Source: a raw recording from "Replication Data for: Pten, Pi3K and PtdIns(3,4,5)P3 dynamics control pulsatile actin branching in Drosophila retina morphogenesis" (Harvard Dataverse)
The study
The authors film living Drosophila retinas (pupal, inferred; exact age not recorded) by confocal microscopy. They compare wild-type eyes with pten3, Pi3K21B and Rac1 Rac2 mutant eyes, Rac1 overexpression and Pi3K-CAAX clones, using reporters of junctions, F-actin, myosin II, Abi, PIP3, Rac1, Pi3K and Pten. Pi3K makes PIP3 and Pten removes it.

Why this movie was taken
It is one of several wild-type recordings of Abi, to be compared with Pi3K21B and pten3 mutant eyes carrying the same reporter. Grey is ubi-GFP::Abi, a subunit of the WAVE regulatory complex. The single panel views ommatidia face-on; each has four cone cells inside two primary pigment cells, surrounded by lattice cells and bristles. There are 60 frames, 60 s apart (0 to 59 min), at 0.128 µm per pixel. No stimulus is recorded. Stacks were z-aligned, Gaussian-smoothed, z-projected and drift-corrected; black margins are padding. Contrast is fixed, with gamma 0.8. The eye is curved and the imaged slab thin, so dark edges, changes in visible area and fading can reflect focus drift or bleaching; sudden whole-field jumps are probably stage, focus or animal movement. The recording was not chosen for what it shows and may be uneventful.

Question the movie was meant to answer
Where is Abi found in the cells of the wild-type retina, and does its level or distribution change over about an hour?

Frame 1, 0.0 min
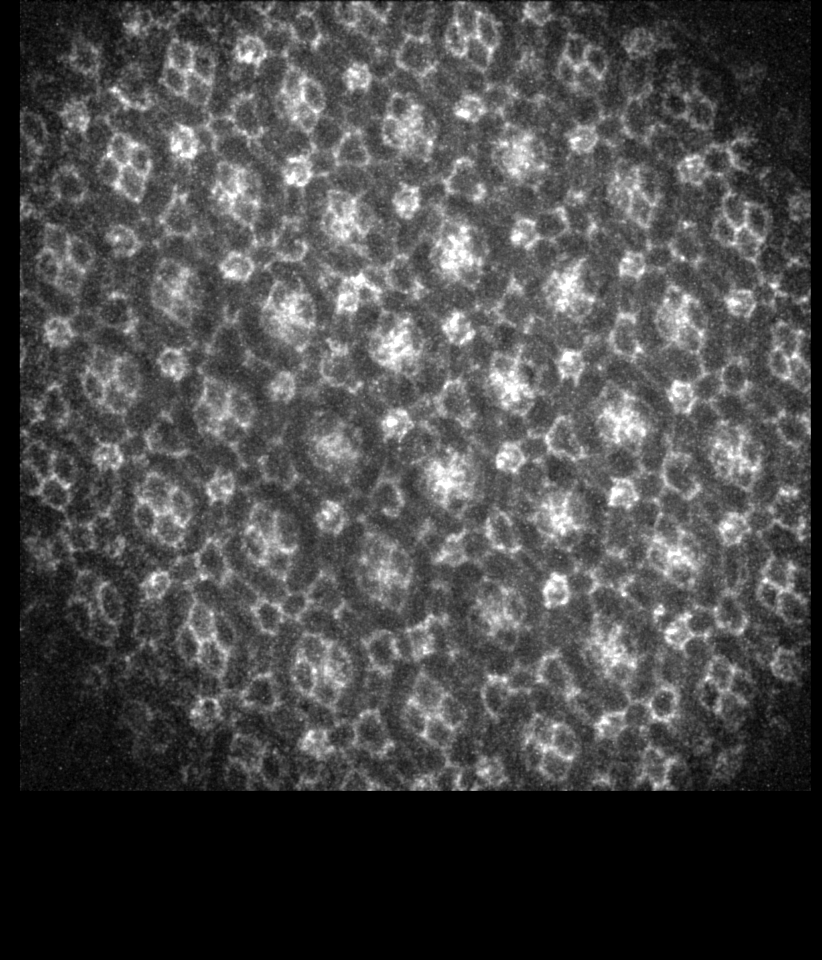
The pupal fly retina is an epithelium of repeating ommatidia, each with four cone cells enclosed by two primary pigment cells and set in a shared lattice of pigment cells and bristle groups. Adhesion, myosin contraction and branched actin growth together shape these cells. Abi belongs to the WAVE complex, which, in other work, Rac1 and PIP3 help recruit and activate at membranes, where it drives Arp2/3 to build protrusive actin networks. Pi3K and Pten set PIP3, so this unperturbed eye is the baseline for the mutants.

At this moment the ommatidial pattern is already laid out, and Abi is unevenly distributed among cell types. It is concentrated in the cone cells, lining their mutual contacts in many ommatidia and forming a patchy apical-looking mesh in others. Bristle groups carry compact, bright Abi rings, and many lattice cells have Abi-rich outlines around dim interiors. The primary pigment cells hold mostly weak, diffuse signal, forming a dim collar around each cone group. Abi thus sits largely at cell borders, where WAVE could act, though presence does not prove activity. The mesh is commoner centrally, probably because the curved eye is sampled at different depths, so changes should be judged within individual ommatidia.

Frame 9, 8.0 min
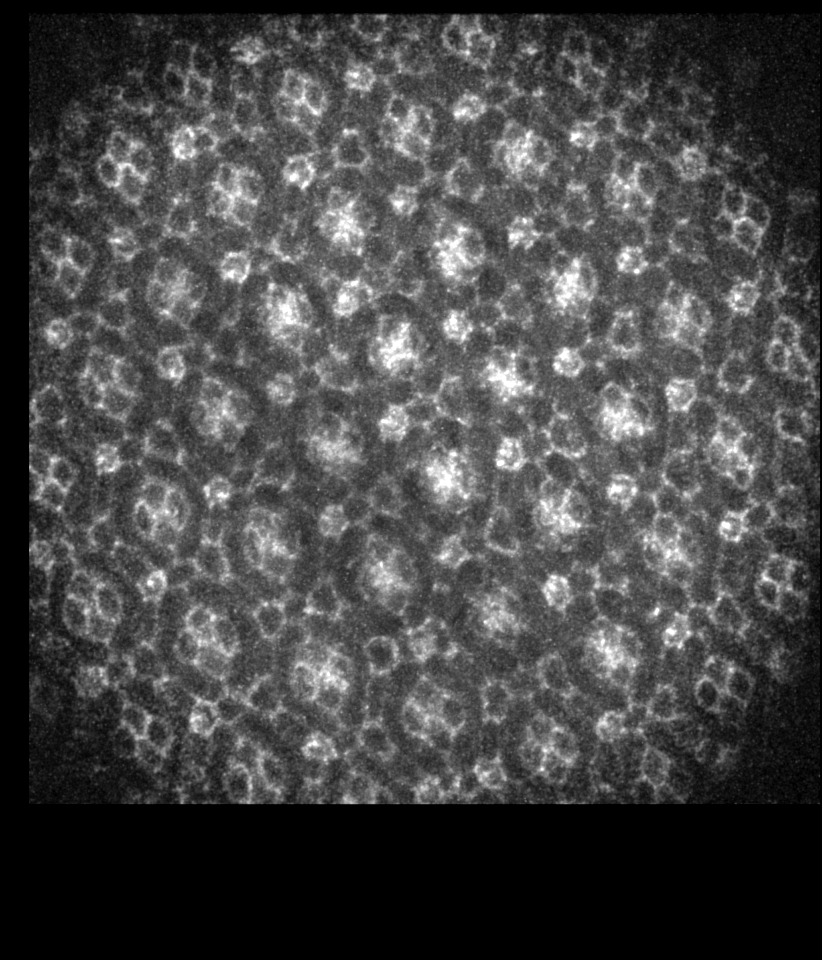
The retina's cell arrangement holds over these eight minutes. Abi stays enriched in cone cells and bristle groups and weak in the primary pigment cells, with no clear sign that tissue-wide recruitment is rising or falling.

What shifts is probably the level being sampled. Toward the upper edge of the eye, some cone groups lose their patchy Abi mesh and show plain four-cell outlines, while ommatidia at the edge fade. At the opposite, lower-left edge, a previously faint cone group becomes clear and cone groups further in fill with diffuse signal. These opposite changes arrive unevenly, with partial reversal, and fit a slight tilt better than coordinated WAVE relocation. Fainter lattice outlines near the centre are therefore not good evidence of Abi loss.

The earlier "apical-looking" label for the mesh was premature: if the eye bulges toward the objective, the rim is sampled most apically, so the mesh may lie deeper than the outlines. Its patches also rearrange within cone groups that stay in view, possibly reflecting Abi turnover, but depth changes could mimic this.

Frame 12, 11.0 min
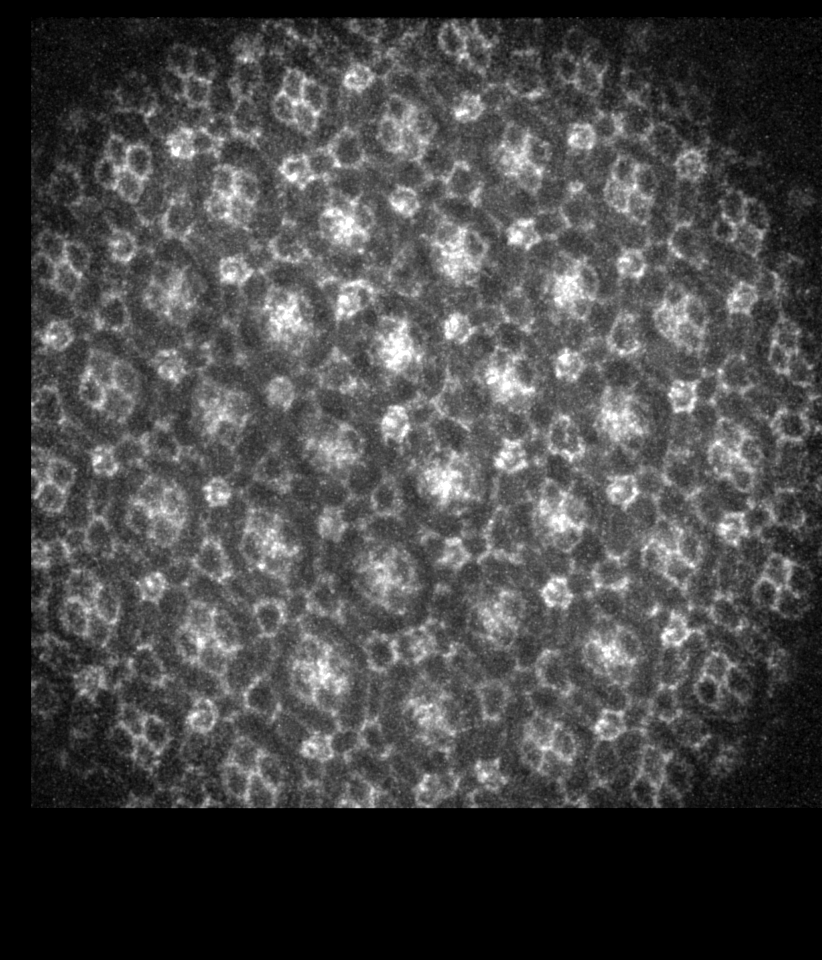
Cone cells keep Abi at two arrangements that seem to belong to different levels of the same cells, and the eye is still shifting between them. In the upper and upper-right ommatidia, the patchy Abi mesh gives way to clearer four-cell outlines. In the lower-left ommatidia the reverse happens, as bordered cone groups fill in with mesh. This continues the earlier trend within three minutes and in opposite directions across the eye, which supports a slight tilt over Abi moving on and off membranes.

Lattice cells may hold a local change of their own. One Abi outline in the lower-left lattice becomes a tighter, more complete ring, while a nearby one weakens. Such close, opposite changes are harder to blame on tilt alone. In other work lattice contacts fluctuate as contraction alternates with WAVE-driven branched actin growth, so this is possibly that turnover, though two cells over three minutes cannot show it.

Primary pigment cells stay dim and bristle groups stay Abi-rich, so cell-type levels look steady.

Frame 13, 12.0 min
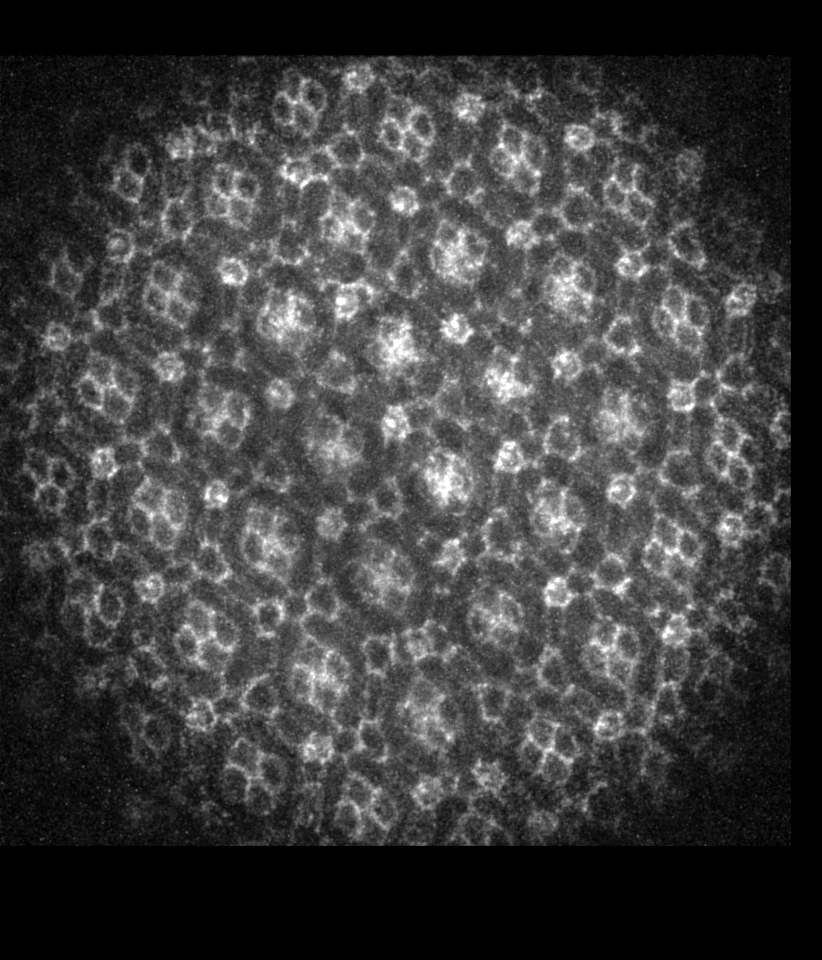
Cone cells probably carry Abi in two zones along their height: borders near the apical surface and a patchy mesh just beneath. Within one minute, ommatidia on every side of the eye trade mesh for crisp four-cell outlines, only the central ones keep it, and cone groups at the rim dim or vanish. WAVE relocation would not make whole rim cells disappear, so the imaged slab most likely moved apically over the dome, together with a sideways jump of the eye. Unlike the earlier opposite-sided changes, this is not mainly tilt, and it strengthens the idea that the mesh lies deeper.

Lattice cells in the lower centre also gain sharper, more complete Abi rings in this step. The ring I earlier thought might reflect local turnover could therefore be a depth effect too.

Primary pigment cells remain dim and most bristle groups within the slab remain Abi-rich, so nothing here indicates altered recruitment.

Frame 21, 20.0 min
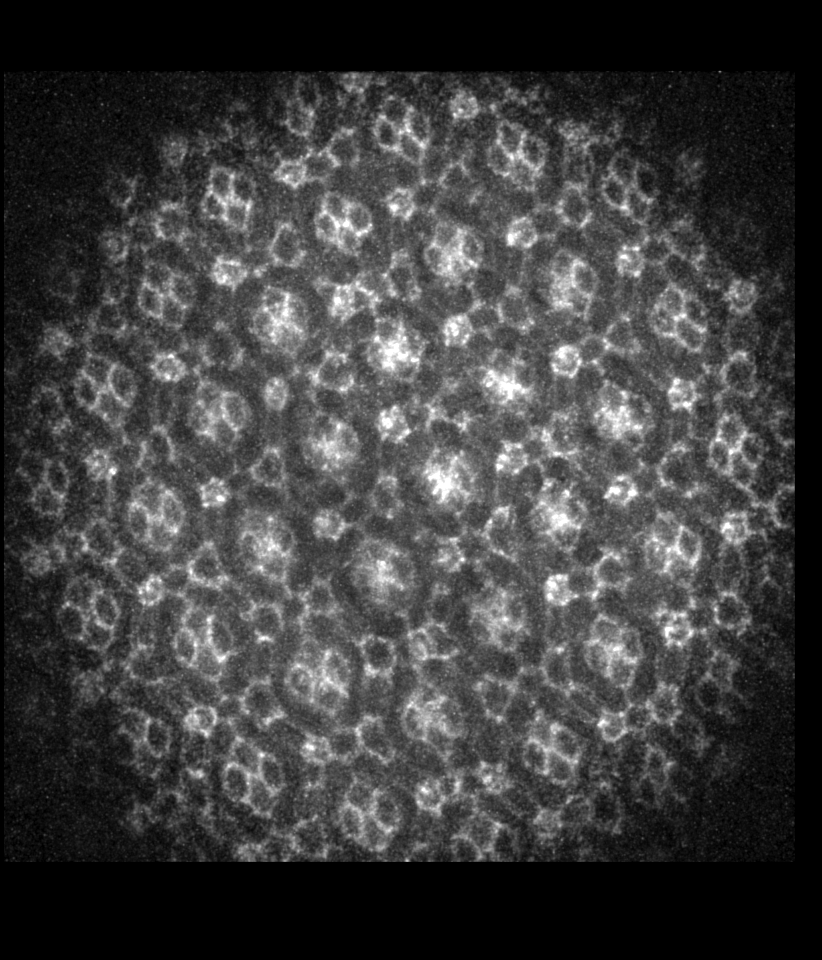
Cone cells keep both Abi arrangements through these eight minutes, and the tilt resumes after the 12-minute jump. Along the upper and left rim, cone groups fade out, and one upper ommatidium just inside that rim trades its mixed mesh for four crisp cell outlines. At the lower-left rim, a faint group emerges as a clear four-cell cluster. The order from rim to centre (absent, outlined, meshed) is preserved, as expected if the mesh lies beneath the apical borders.

Within central cone groups that stay meshed, Abi patches keep changing shape from minute to minute, possibly WAVE cycling on and off membrane, as it does in other cells. The meshed groups at and below the centre also all brighten, by about 9% on average, while those nearer the upper rim do not. That one-sided gain is better explained by the tilt carrying those cells deeper into the slab than by new recruitment.

Lattice Abi outlines open, close and brighten individually without a common direction, so they show no lasting change. Primary pigment cells stay dim and bristle groups Abi-rich, again suggesting a steady wild-type distribution.

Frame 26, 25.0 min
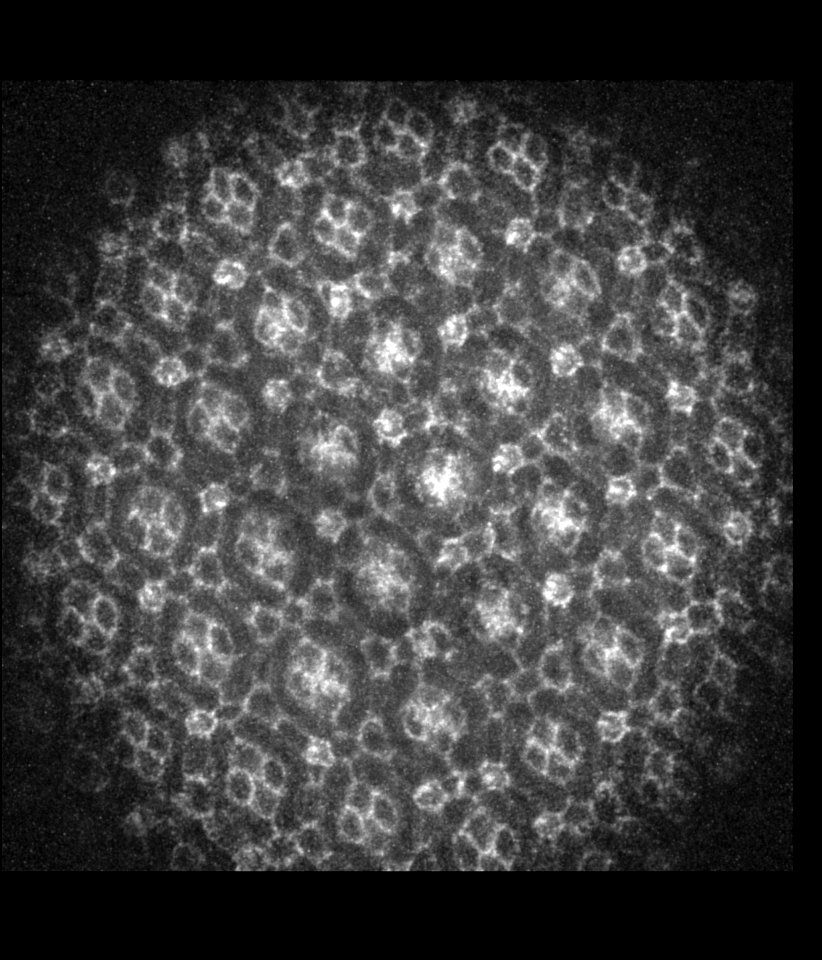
Individual lattice cells probably gain and lose border Abi over several minutes, on top of the continuing drift in sampled level. In the upper-right lattice, one cell that carried a bright Abi ring at 12 to 16 minutes has only a faint, broken outline by 20. It regains a closed, roughly triangular ring by 23 to 24 minutes and keeps it at 25, although dimmer than before. The adjacent bristle group barely changes, while another lattice outline nearer the rim weakens at 21 to 22 minutes, recovers by 23 to 24 and weakens again at 25. Such cell-specific changes fit local WAVE recruitment and release better than tilt alone. In other work on this tissue, contacts between lattice cells oscillate between contraction and growth (PMC12848579), but without an F-actin or junction marker these Abi changes cannot be tied to actin growth or contact length.

Cone cells still follow the depth pattern. An upper rim group resolves into four crisp outlines and its neighbour toward the right fades, while an upper-left group further in trades mesh for outlines. The most central groups keep their shifting mesh and, with those just below them, are now about 14% brighter than at 12 minutes, as the tilt predicts. Primary pigment cells remain Abi-poor, so the cell-type distribution is unchanged.

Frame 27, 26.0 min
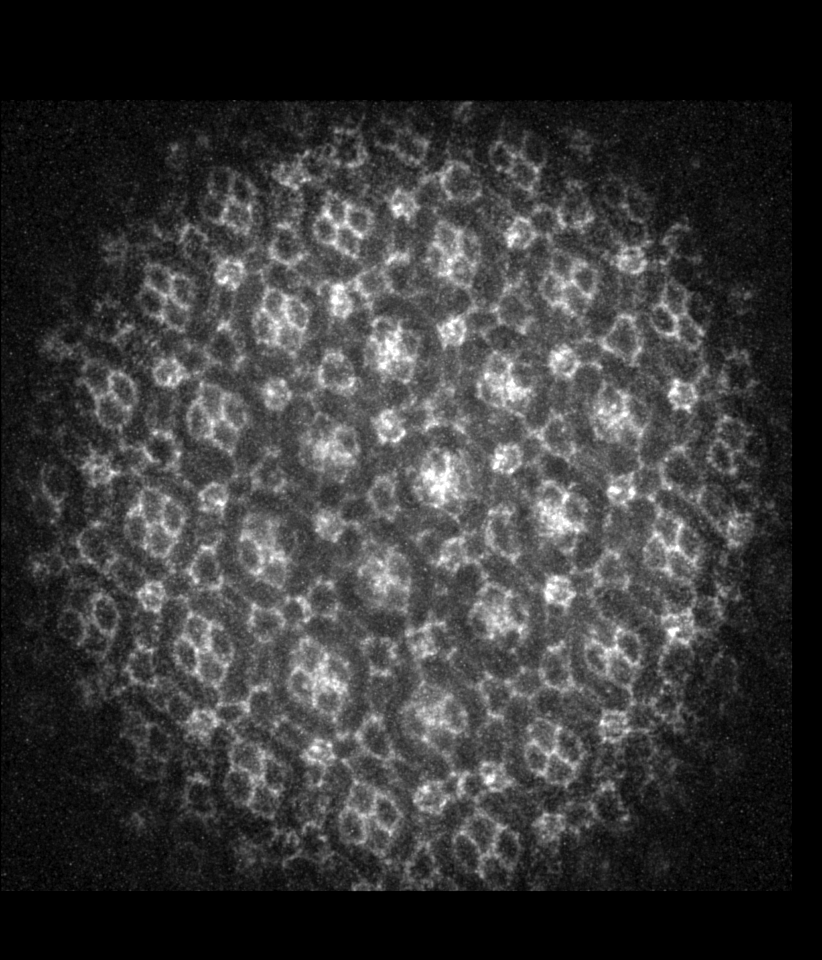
The cone cells repeat the response seen at 12 minutes, which strengthens the view that their Abi outlines sit apical to the patchy mesh. Within one minute, groups between centre and rim on several sides of the eye resolve from mixed mesh into four crisp outlines, while rim groups at the top, left and lower left dim or lose cells. The eye also jumps sideways, so the slab most likely moved apically again. Abi is unlikely to relocate this fast in so many ommatidia at once. The fit is imperfect: one lower-central group loses an outlined cell and becomes more diffuse, perhaps through added tilt.

Two lattice cells near the centre gain fuller Abi rings in the same step, so the ring-building I attributed to local recruitment at 25 minutes could partly be depth too. That upper-right ring itself stays closed. Primary pigment cells remain Abi-poor and bristle groups within the slab Abi-rich, giving no sign of altered recruitment.

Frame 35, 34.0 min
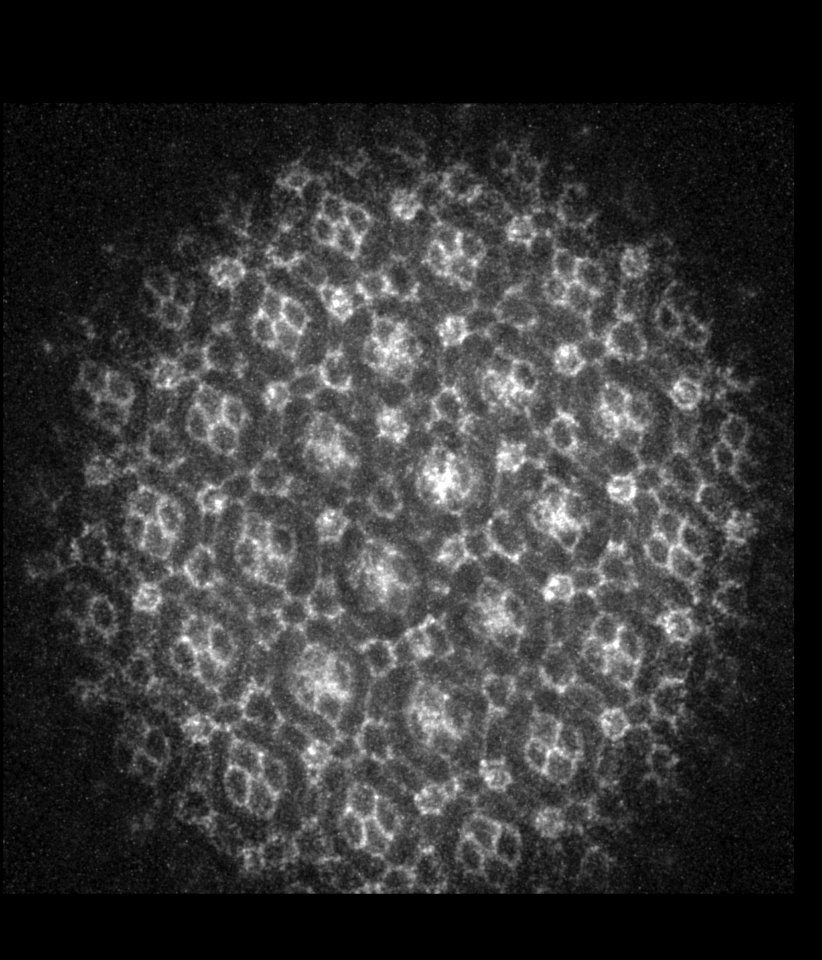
Lattice cells again vary individually in border Abi, though as a partial flicker rather than a clean loss and return. In the upper-left lattice, a cell with a nearly complete Abi ring at 26 minutes thins by 28, is reduced to separate fragments by 30, and partly refills from 31 to 32. By 34 it has a bright, C-shaped border, still open on one side. Measured against its surroundings, the border falls only about 10% before recovering, and it had also been broken a minute before 26, so the cell may be fluctuating repeatedly. The nearby cone mesh and bristle groups persist, and the sampled level in this area drifts mostly one way, so depth alone explains the reversal poorly. Brief WAVE release and return at the border is possible, but one cell cannot establish it. Elsewhere, two lattice cells just right of centre finish with tighter, fuller rings.

Cone cells still follow the tilt. An upper-left rim group dims from 27 minutes and is essentially lost, its neighbour to the left fades, and a group further in sharpens from mixed mesh into outlines. Lower-left of centre, another trades outlines for mesh.

Primary pigment cells stay Abi-poor and bristle groups Abi-rich, so Abi's distribution among cell types remains steady despite these fluctuations.

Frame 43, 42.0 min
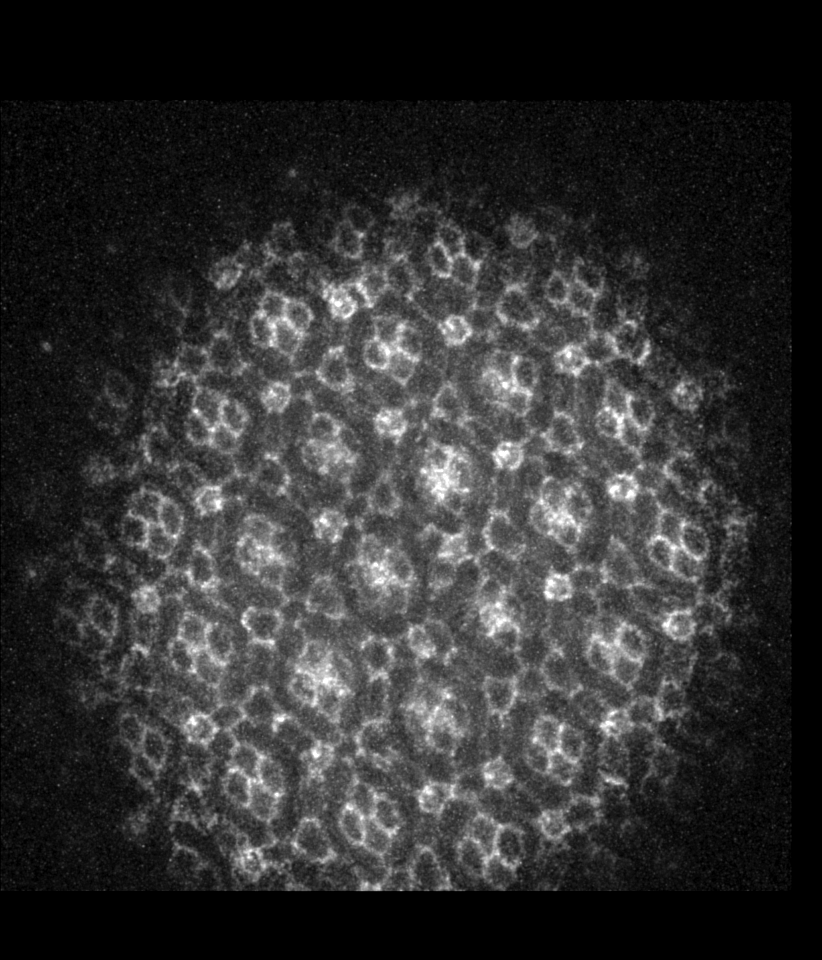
Cone cells now show the depth order inside single ommatidia. Near the top of the eye, one group goes from mixed mesh to crisp outlines by 39 to 41 minutes and then begins to dim. The next group inward keeps its mesh until about 39 minutes and resolves into four outlines by 42. Their outer neighbour, already outlined at 34, is mostly lost. This rim-to-centre sequence, quickest after 39 minutes, strongly supports Abi-lined borders lying apical to the mesh. Bristle groups along this rim fade too, so the cause is most likely tilt or focus drift, not Abi release. At the opposite, lower-left rim, a faint cone group becomes clearer.

Some lattice cells still change individually: left of centre, one builds a closed Abi ring while a small neighbouring ring disappears. This possibly reflects local WAVE turnover, though depth may contribute.

Primary pigment cells remain Abi-poor and central cone groups Abi-rich, so the wild-type distribution persists.

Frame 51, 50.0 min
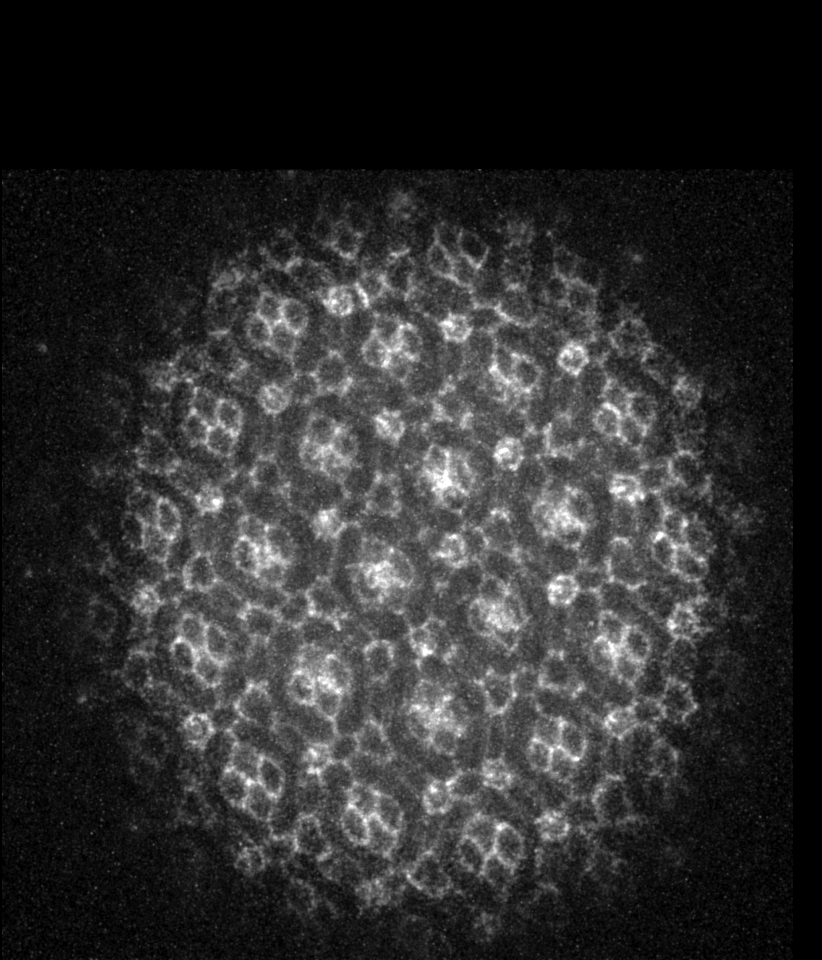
Cone cells show the apical-to-deeper order again, this time mainly at the lower left. The rim group there that had become clearer by 42 minutes fades, mostly by 45, and its neighbour up the left rim is nearly lost. A meshed group further in then resolves two cells into Abi rings at 47 to 49 minutes. The visible eye shrinks a little on its other sides too, so by 48 minutes a net apical shift of the slab fits better than tilt alone. Near the top, the inner groups switch between mesh and partial outlines from minute to minute without a lasting change, and the most central mesh persists.

At 49 minutes the eye jumps sideways by about 10 µm. Unlike the jumps at 12 and 26 minutes, this one recovers some of the rim and brightens nearly all cone groups, by about 5%, and no mesh is swept away. The slab probably moved slightly deeper, so depth rather than sideways motion decides which Abi arrangement the cone cells show.

Lattice cells remain individually variable. The Abi ring left of centre stays closed to about 45 minutes, thins from 46 and is faint by 50. A nearby cell, whose outline closes by 44, brightens into a triangular ring at 46 to 47 and is dimmer and rounder by 50. This is possibly WAVE turnover as the cell reshapes, though depth is a confounder.

Primary pigment cells stay Abi-poor and bristle groups Abi-rich.

